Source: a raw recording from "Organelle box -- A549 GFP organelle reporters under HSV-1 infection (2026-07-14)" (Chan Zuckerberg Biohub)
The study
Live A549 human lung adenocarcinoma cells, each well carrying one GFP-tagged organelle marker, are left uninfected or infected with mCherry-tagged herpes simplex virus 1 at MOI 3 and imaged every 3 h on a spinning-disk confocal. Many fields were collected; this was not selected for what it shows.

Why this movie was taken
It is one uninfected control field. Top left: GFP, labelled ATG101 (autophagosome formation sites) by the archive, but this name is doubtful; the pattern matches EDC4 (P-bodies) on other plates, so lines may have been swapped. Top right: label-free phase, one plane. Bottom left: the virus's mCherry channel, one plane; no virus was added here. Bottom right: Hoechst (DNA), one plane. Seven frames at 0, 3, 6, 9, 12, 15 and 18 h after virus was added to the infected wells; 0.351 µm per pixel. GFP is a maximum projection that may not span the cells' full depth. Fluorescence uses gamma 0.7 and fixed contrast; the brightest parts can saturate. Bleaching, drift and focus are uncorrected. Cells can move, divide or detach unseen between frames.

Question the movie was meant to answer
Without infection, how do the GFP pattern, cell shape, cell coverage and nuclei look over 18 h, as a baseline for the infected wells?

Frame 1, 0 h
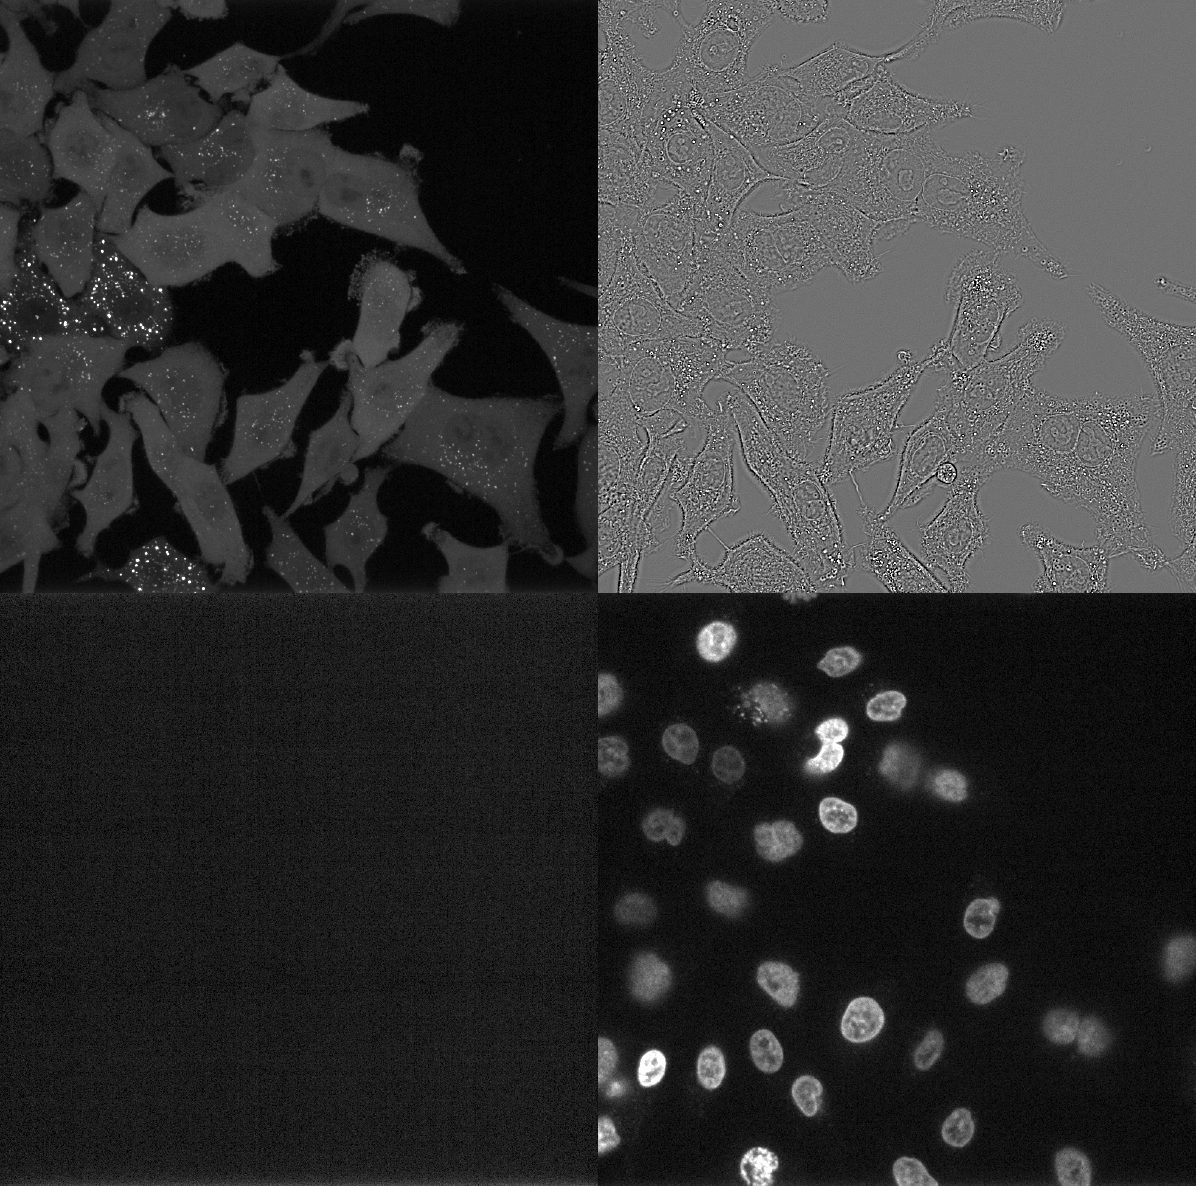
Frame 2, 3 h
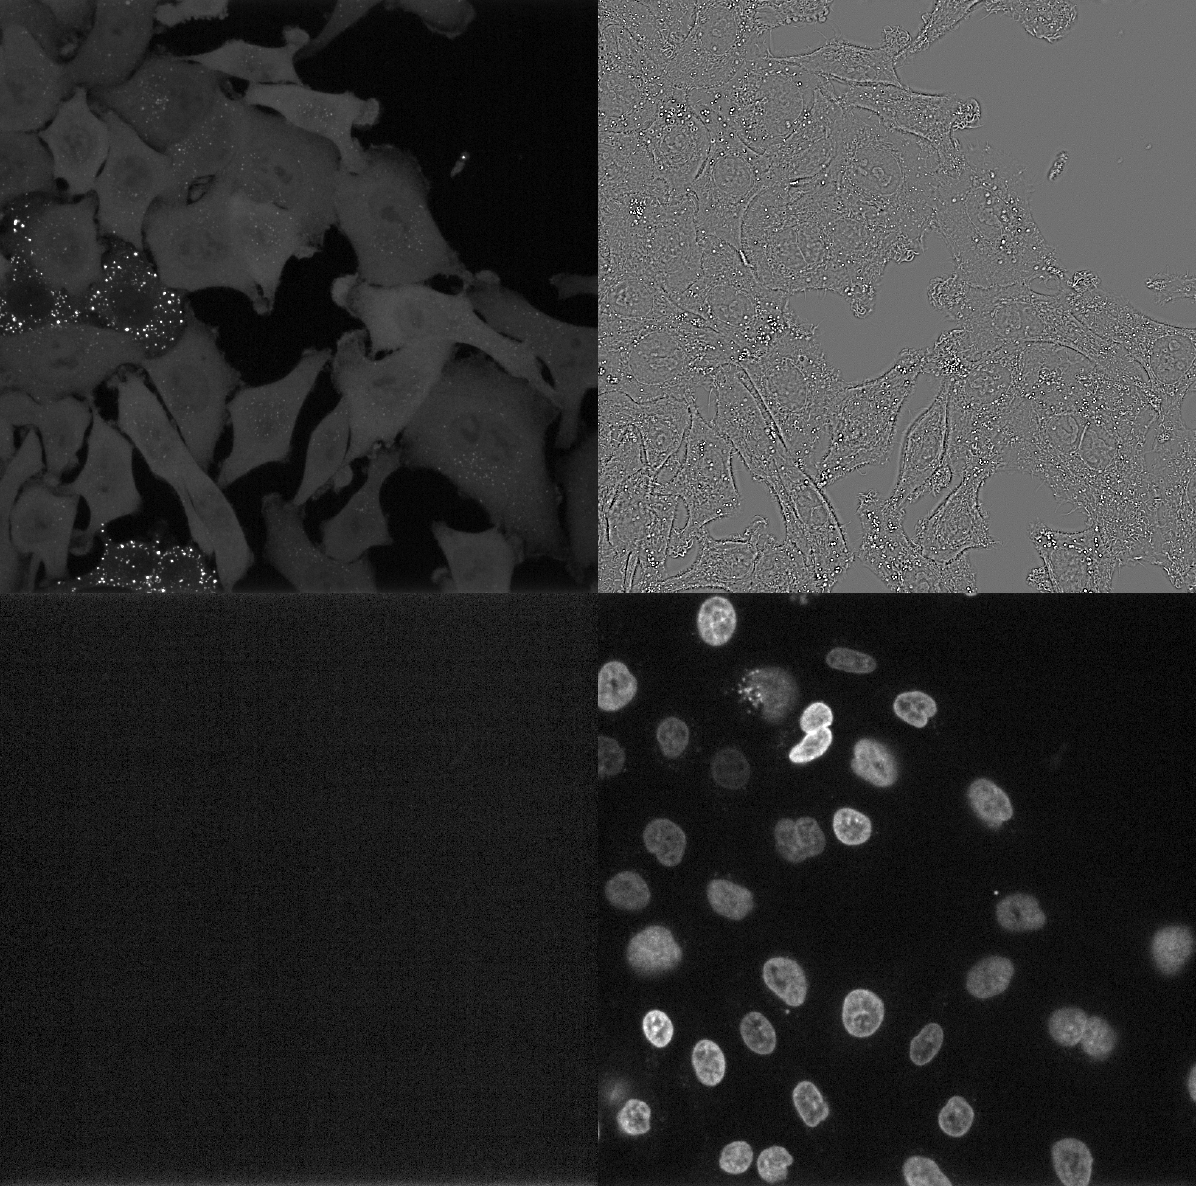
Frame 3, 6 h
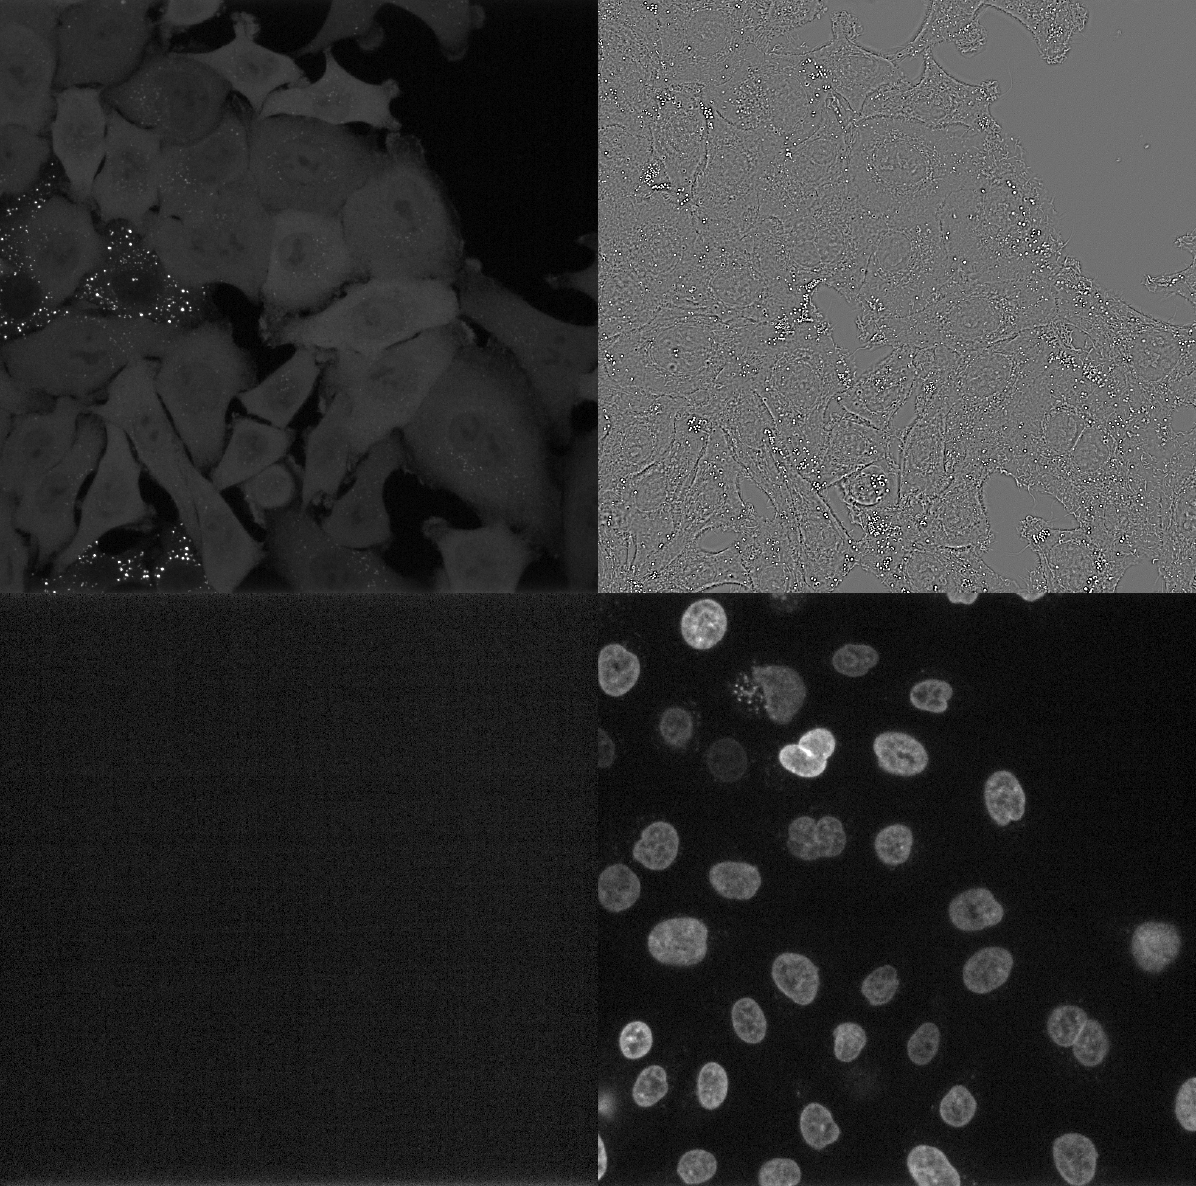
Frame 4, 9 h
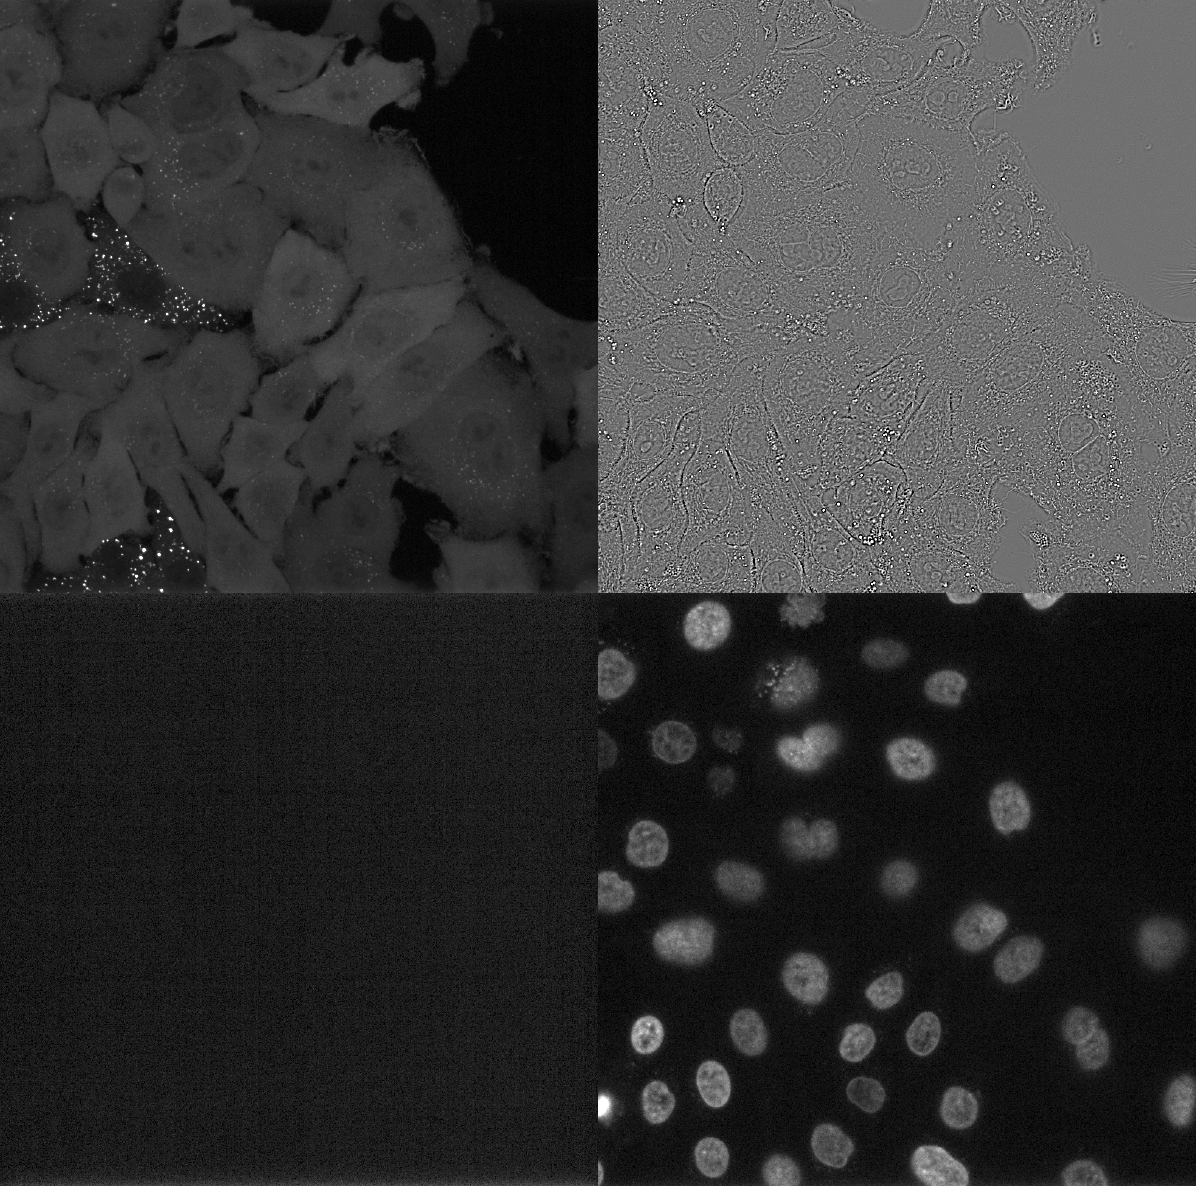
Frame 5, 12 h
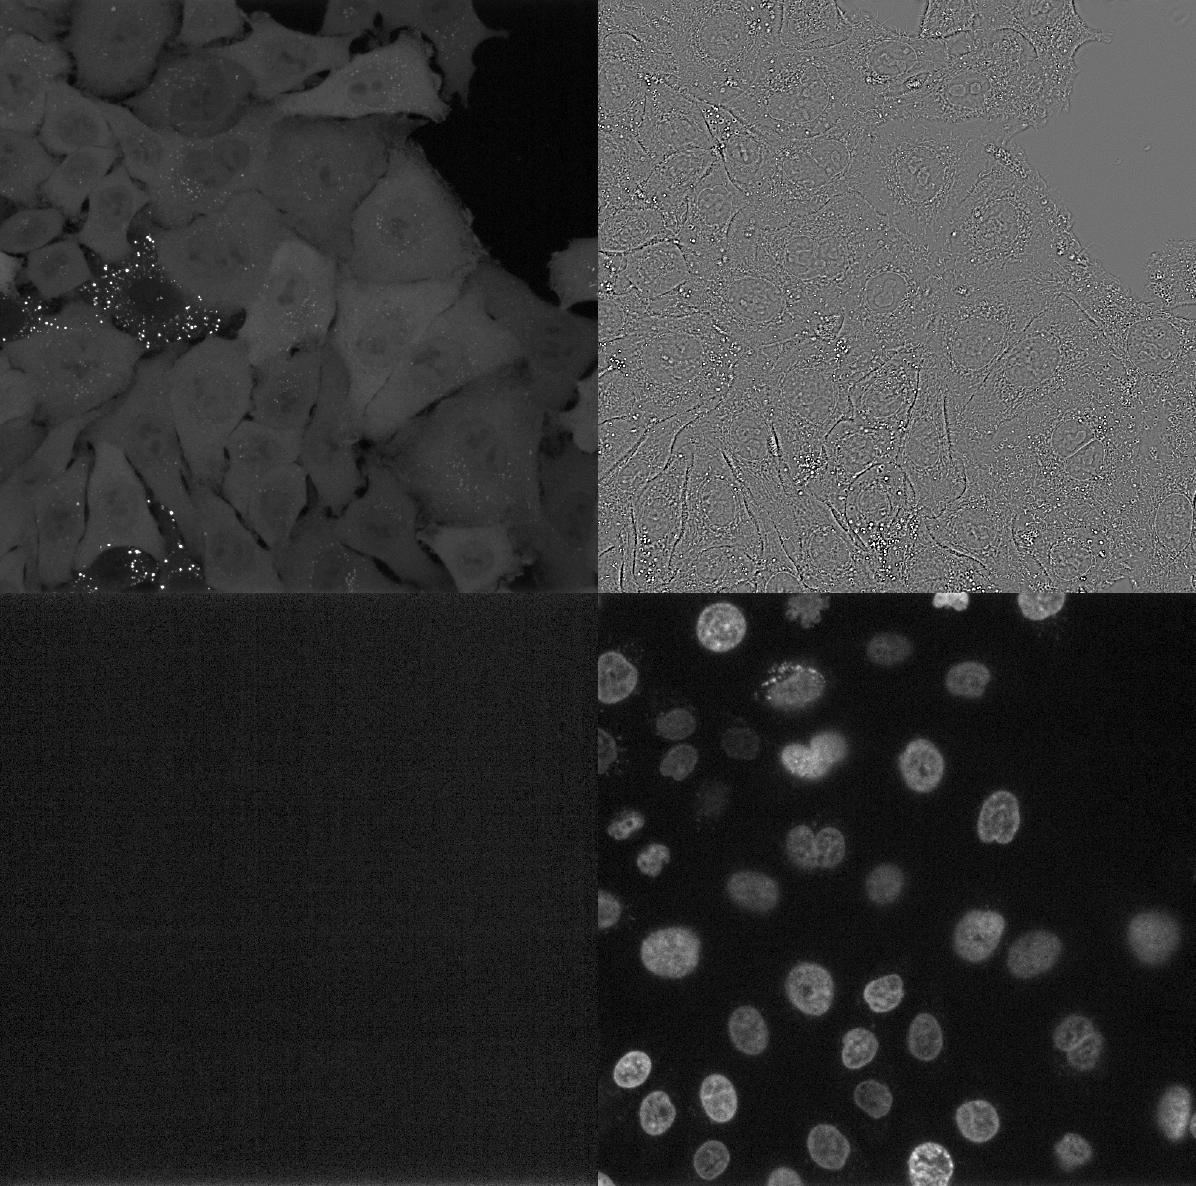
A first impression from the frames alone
A minority of spot-rich, low-haze cells keeps its condensate state for 18 h and through two probable divisions. Frames: a few cells hold many large bright GFP spots over cytoplasm about 60% as bright as in their neighbours. They keep this at every time point while ordinary cells touching them do not acquire it. The bottom cell (by 3 h) and the star-shaped left cell (by 18 h) are each replaced by two spot-rich cells, and no ordinary cell visibly converts. Inference: the lower haze means higher expression alone does not explain the state. It could be a clone with a different tag or copy number, a heritable condensation state, or a contaminating tagged line. The doubtful plate label and odd cells in other fields make mixed lines plausible. If it is one line, this would be a stable bistable condensate state in the baseline, which could be misread as a virus effect in infected wells.

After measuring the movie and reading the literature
Stray spotted cells, probably a mixed reporter line
Three of 38 measured cells in an uninfected control carry many large green spots over a dim background and, in both of the divisions seen, both daughters look the same, most simply because a different reporter line or clone is mixed in, though no genetic test exists to show that.

No genetic or antibody test exists here, so the cause of this pattern is untested. The pattern itself is seen. In the main field 3 of 38 measured cells at 0 h have many large green spots on a dim ground. Around their nuclei, spots cover 7.6-25.7% of the area in 26 observations and at most 3.5% in 287 ordinary ones. Cytoplasmic haze is 0.57-0.74 of ordinary and nuclear haze 0.41-0.51.

Both divisions seen (2 of 2) gave two spot-rich daughters. The bottom cell has clumped chromatin at 0 h and two nuclei at 3 h; the star-shaped cell's nucleus of 2031 px is replaced at 18 h by two of 972 and 1081 px with about half its Hoechst signal each. A similar cell in another field of the well becomes two by 9 h, without a measured halving. Two infected cells are a weaker match.

Several measurements go against a clean two-class picture. Nuclear haze and nucleus/cytoplasm ratio overlap between classes. Spot coverage in the spot-rich cells drifts from 0.25 to 0.09 by 15 h. Other fields have ordinary-haze cells with 6-12% spot coverage. Haze plus spots is 1.12 of ordinary at 0 h and 0.73-0.91 later, so spots may simply draw down one shared pool.

A mixed line or founder clone remains the simplest account of inheritance and lack of switching (about 75%). Cytoplasm-matched ordinary cells show neither the spots nor the low nucleus. Two cells in another well have a saturating surface pattern unlike their neighbours, and the archive holds a plasma-membrane reporter; this makes straying plausible, not shown.

The maximum projection could lower contrast between nucleus and cytoplasm, stack spots from several depths and enlarge them with saturation, so the ratio and spot sizes are soft. It should not create the class difference, since neighbours in the same frames differ in 7 of 7 frames. The 3 h gaps hide mitosis itself, and 17 of 26 observations are near the image edge.

The nearest opened paper finds that P-bodies number 3-9 per cell, disperse around nuclear-envelope breakdown and keep no memory of number. Spots persisting with clumped chromatin are mild evidence against ordinary P-bodies, as early prophase would allow them. Mixed cultures are a known problem. What remains is a caution for this dataset: score such cells at 0 h before blaming the virus for large spots.

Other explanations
1. Same line, other founder clone (copy number, aggregating tag): about 20%, part of the 75%. Fits inheritance and the near-equal pool at 0 h. 2. One line with a heritable spot-rich state: about 12%. For: near-conserved GFP pool, lower haze, both daughters alike, ordinary-haze cells with many spots in A3_5 and D3_6. Against: no switching seen, but only 3 founders over 18 h; within the spot-rich class haze does not fall as spots rise (rank correlation +0.09). 3. Long-lived physiological state (stress, autophagy, cell size): about 8%. For: spot fraction drifts down in both classes from 0 to 3 h. Against: class kept through two divisions. 4. Autofluorescence, debris or focus: about 2%; GFP-only, cell-bound in 7 of 7 frames. 5. Daughters are immigrants: about 3%; 3 h gaps, but nuclear area and Hoechst nearly halve at 15-18 h.

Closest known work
Nearest opened: PMC3534667 (passages). U2OS GFP-Dcp1a; P-bodies mostly vanish during or minutes before nuclear-envelope breakdown and reform after mitosis, with no memory of number; 3-9 per cell, 100-300 nm. Same: cytoplasmic spots followed through division. Different: more and larger spots here, in a class kept by both daughters. What is left as new is only the presence of such cells in this dataset. PMC5249119 (passages): 46% of 278 tumour lines cross-contaminated or misidentified by STR; same kind of problem, different lines, whereas reporter lines from one A549 parent should share an STR profile (inference). Abstracts only: PMC5638414 (misidentified lines), PMC9987799 (P-body assembly), PMC13067766 and PMC9917509 (condensate-linked memory in a model and in yeast).

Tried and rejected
Withdrawn from the first draft: that the diffuse pool is clearly distributed differently in every spot-rich cell (ratios overlap), that no intermediates exist (true only of spot fraction in the main field), and a third division counted as shown (A3_5 lacks a measured halving). The star-region spot counts of 76 and 72 are not per-cell counts, as the box includes ordinary neighbours. Nucleolar-shadow and GFP-Hoechst tests did not separate the classes (0.86 against 0.85; correlations near 0), which goes against a visible difference in nucleoli but is weak with single-plane Hoechst. B3_0 threshold hits (28) were not used: many are the saturated cells and others were not checked one by one. First script failed on saving.

